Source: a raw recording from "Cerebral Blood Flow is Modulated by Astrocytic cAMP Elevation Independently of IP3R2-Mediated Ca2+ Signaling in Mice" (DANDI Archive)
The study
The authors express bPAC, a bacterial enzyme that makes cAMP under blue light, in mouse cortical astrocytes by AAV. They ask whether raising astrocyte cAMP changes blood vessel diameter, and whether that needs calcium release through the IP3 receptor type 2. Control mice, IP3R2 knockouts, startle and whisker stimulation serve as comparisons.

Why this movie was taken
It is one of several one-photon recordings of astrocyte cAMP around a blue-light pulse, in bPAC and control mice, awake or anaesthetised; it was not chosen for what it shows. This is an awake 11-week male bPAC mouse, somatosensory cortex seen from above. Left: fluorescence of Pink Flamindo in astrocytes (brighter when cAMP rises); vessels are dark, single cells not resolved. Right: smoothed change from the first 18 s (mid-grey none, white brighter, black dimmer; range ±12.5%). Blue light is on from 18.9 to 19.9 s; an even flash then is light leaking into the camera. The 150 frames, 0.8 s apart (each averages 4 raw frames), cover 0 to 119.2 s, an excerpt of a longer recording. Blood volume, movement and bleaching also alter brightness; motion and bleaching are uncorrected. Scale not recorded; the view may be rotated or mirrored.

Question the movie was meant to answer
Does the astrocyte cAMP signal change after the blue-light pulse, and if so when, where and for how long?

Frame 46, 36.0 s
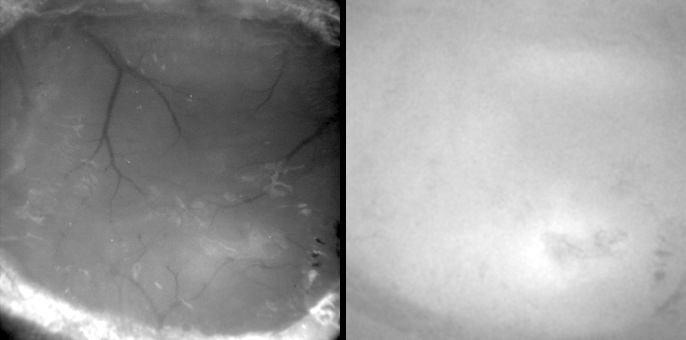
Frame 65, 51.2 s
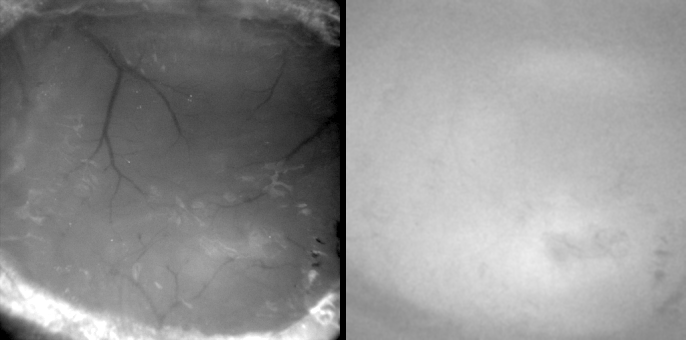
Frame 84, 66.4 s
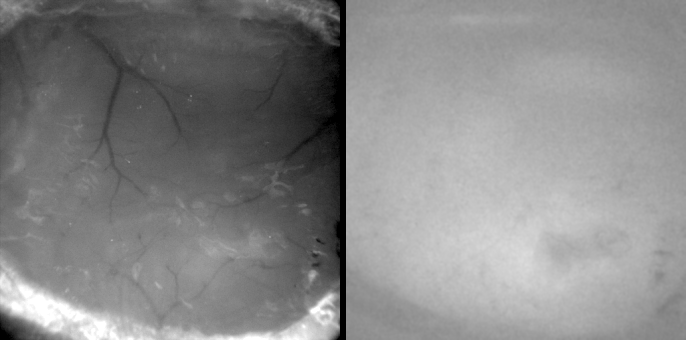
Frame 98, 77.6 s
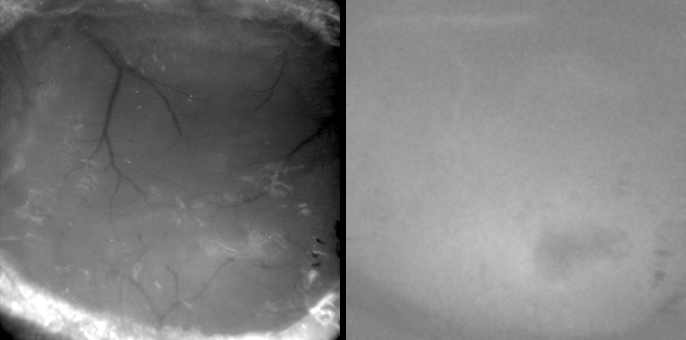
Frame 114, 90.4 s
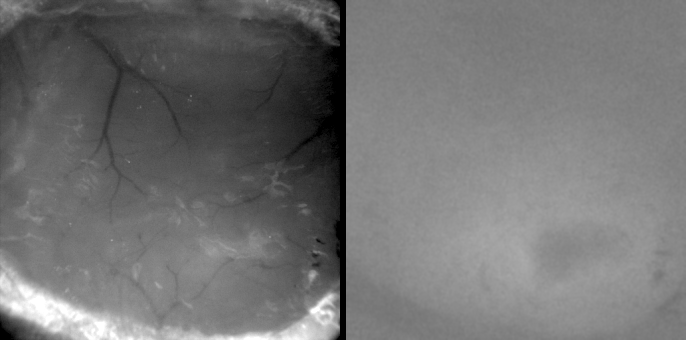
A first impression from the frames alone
Vessel excursions change sign over the movie: mostly dark during high cAMP, mostly bright once cAMP has fallen. Frames: in sampled frames at 23.2, 30.4, 33.6, 40.8, 44.0 and 47.2 s the vessel is a dark line; at 57.6, 84.8, 91.2, 98.4, 101.6, 108.8, 112.0 and 115.2 s it is a bright line, beyond its nearly absent pre-light trace. Notes treated the reversals as evidence against a sustained diameter change, but the bias in sign may be a slow trend under the fluctuations: more blood content early, less late. Inference: slow tone change following astrocyte cAMP, an arousal drift, or an optical effect of brighter surroundings. The optical effect could make the vessel darker early but does not readily explain it being brighter than baseline late.

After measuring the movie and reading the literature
Vessel dark-to-bright drift is mostly fading indicator glow
In this mouse, vessels look darker than their surroundings just after the blue light and brighter a minute or so later mainly because the glowing tissue around them fades, and there is no sign here that the vessels slowly change tone.

Tests that could not be run come first: there is no blood-volume channel, true diameter or behaviour record, only one awake control, and a paired anaesthetised movie for only one mouse, PF1. The explanation below is tested in that mouse alone.

The observation is real. Against its flanks the trunk vessel sits at -0.44% between 22 and 48 s and +0.60% between 96 and 119 s, with a pre-light SD of 0.18%. Six of seven traced pieces change sign; off-vessel lines do not. The image moves by no more than 0.06 px. The drift repeats in three of three other awake bPAC movies and is absent from the one control.

That looks like a cAMP-linked change in tone. The anaesthetised movie of PF1 argues otherwise. There, vessels are fully dark in the first frame free of light leak and then lose their darkness in step with the surrounding glow. A vessel is unlikely to dilate so fast and then follow brightness so closely (inference). More simply, some light over a vessel does not respond to cAMP, so the vessel gains a smaller percentage than the tissue.

This was tested with nothing fitted to the awake data. Ratios of darkness to glow from the first four clean anaesthetised frames predicted the awake early-to-late change within 0.06 percentage points in six of six matched vessels (trunk 1.04 predicted, 0.98 observed). After subtraction no vessel changes sign. In 222, a second awake movie of PF1 with heavy motion, the fit is poorer: five of six vessels change less than predicted (trunk 1.64 against 1.03). So it shows no extra late loss of blood, but it does not confirm the numbers.

The first reader was right that this effect cannot lift a vessel above baseline. In the main movie a pallor of +0.11 to +0.75% remains in six of six vessels; in 222 it shrinks and one of six ends negative. Control windows vary by -0.7 to +0.3%. Its cause is untested. Short bright events co-vary with tissue brightness, also in the control, as arousal or movement would produce (inference). The dark peak at 23-25 s may be a response to seeing the light, as in PMC10487464, though this control shows little of it.

Against my reading: measured camera offset supplies only part of the ratio; the ratio declines with time and may contain dilation during the 3 s pulse; removing offset alone leaves a late fall in vessel contrast in bPAC movies but not in the control. For 253 and 310 tone change stays open.

Frame averaging cannot create the drift; the percent-change display can. The source paper was not found in the open archive.

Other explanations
1. Slow tone change following cAMP (more blood early, less late). For: drift in 4 of 4 awake bPAC movies and 0 of 1 control; removing only the measured camera offset still leaves vessel contrast (dip) falling from +3.6% to -6.0% in the main movie, +0.6 to -3.5% in 253 and +2.0 to -8.8% in 310, against -0.5% to -0.5% in the control. Against: instant onset and proportionality under anaesthesia, the 6 of 6 prediction, no extra late change in 222, inconsistent widths. About 12% in PF1; open in 253 and 310.
2. Light-evoked startle: fits the bright frame at 20.8 s and dark peak at 23-25 s and published dilation to light in awake controls (PMC10487464). Explains about the first 10 s only. Against: weak or absent in this control (mean dip +1.6% in the first 5 s).
3. Arousal or movement. Flickers co-vary with flank brightness (detrended r 0.79 main, 0.55 control) and the control has excursions of about 1%. Good for flickers and perhaps the pallor; behaviour not recorded.
4. Bleaching. Can brighten vessels late where the surround falls below baseline (222 about -2.9%; 253 and 310 about -1%); not in the main movie, where it is still +0.5%.
5. Motion: excluded in main (<=0.06 px); large in 222 (up to about 7-8 px).

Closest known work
Nearest opened: PMC10487464 (passages). Same: awake thinned-skull somatosensory cortex under a blue LED; arteriole diameter rose for about 10 s in opsin (14.5%) and control mice (17.9%), attributed to seeing the light. Differs: astrocyte Ca2+, labelled plasma, no late phase. Left as new after it: only a possible small lasting pallor, unproven.
PMC11931294 (opened, passages): locomotion lowers blood content early in large draining veins; resembles the short bright events; no cAMP.
PMC6981284 (opened by keyword, no match): astrocyte Ca2+ and cAMP during vigilance; no vessel passage found.
PMC5759369 (not opened): haemoglobin hampers green fluorescence imaging and needs correction; same general caution.
PMC5544736 (not opened): Pink Flamindo.

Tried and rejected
FWHM as calibre: no shared trend. Camera offset from noise scaling (1,280-1,516 units, left panel, five steady movies): real but too small alone. Off-vessel lines: no effect. Motion: excluded in main. Movie 222: usable only after registration; its noise-based offset estimate was unreliable. A constant pallor as a general result: rejected, since it shrinks in 222. One traced line in 310 ('Lv') lay off its vessel (dip depth 0.002) and was dropped. Ratios for 253 and 310 cannot be obtained independently. Projection and excerpting: four-frame averaging and the smoothed right panel cannot make a minute-long vessel-shaped drift, but the percent-change display itself does, by dividing by a baseline that contains unresponsive light; leak frames were excluded; the excerpt leaves 18 s of baseline, so earlier slow drift is unseen.

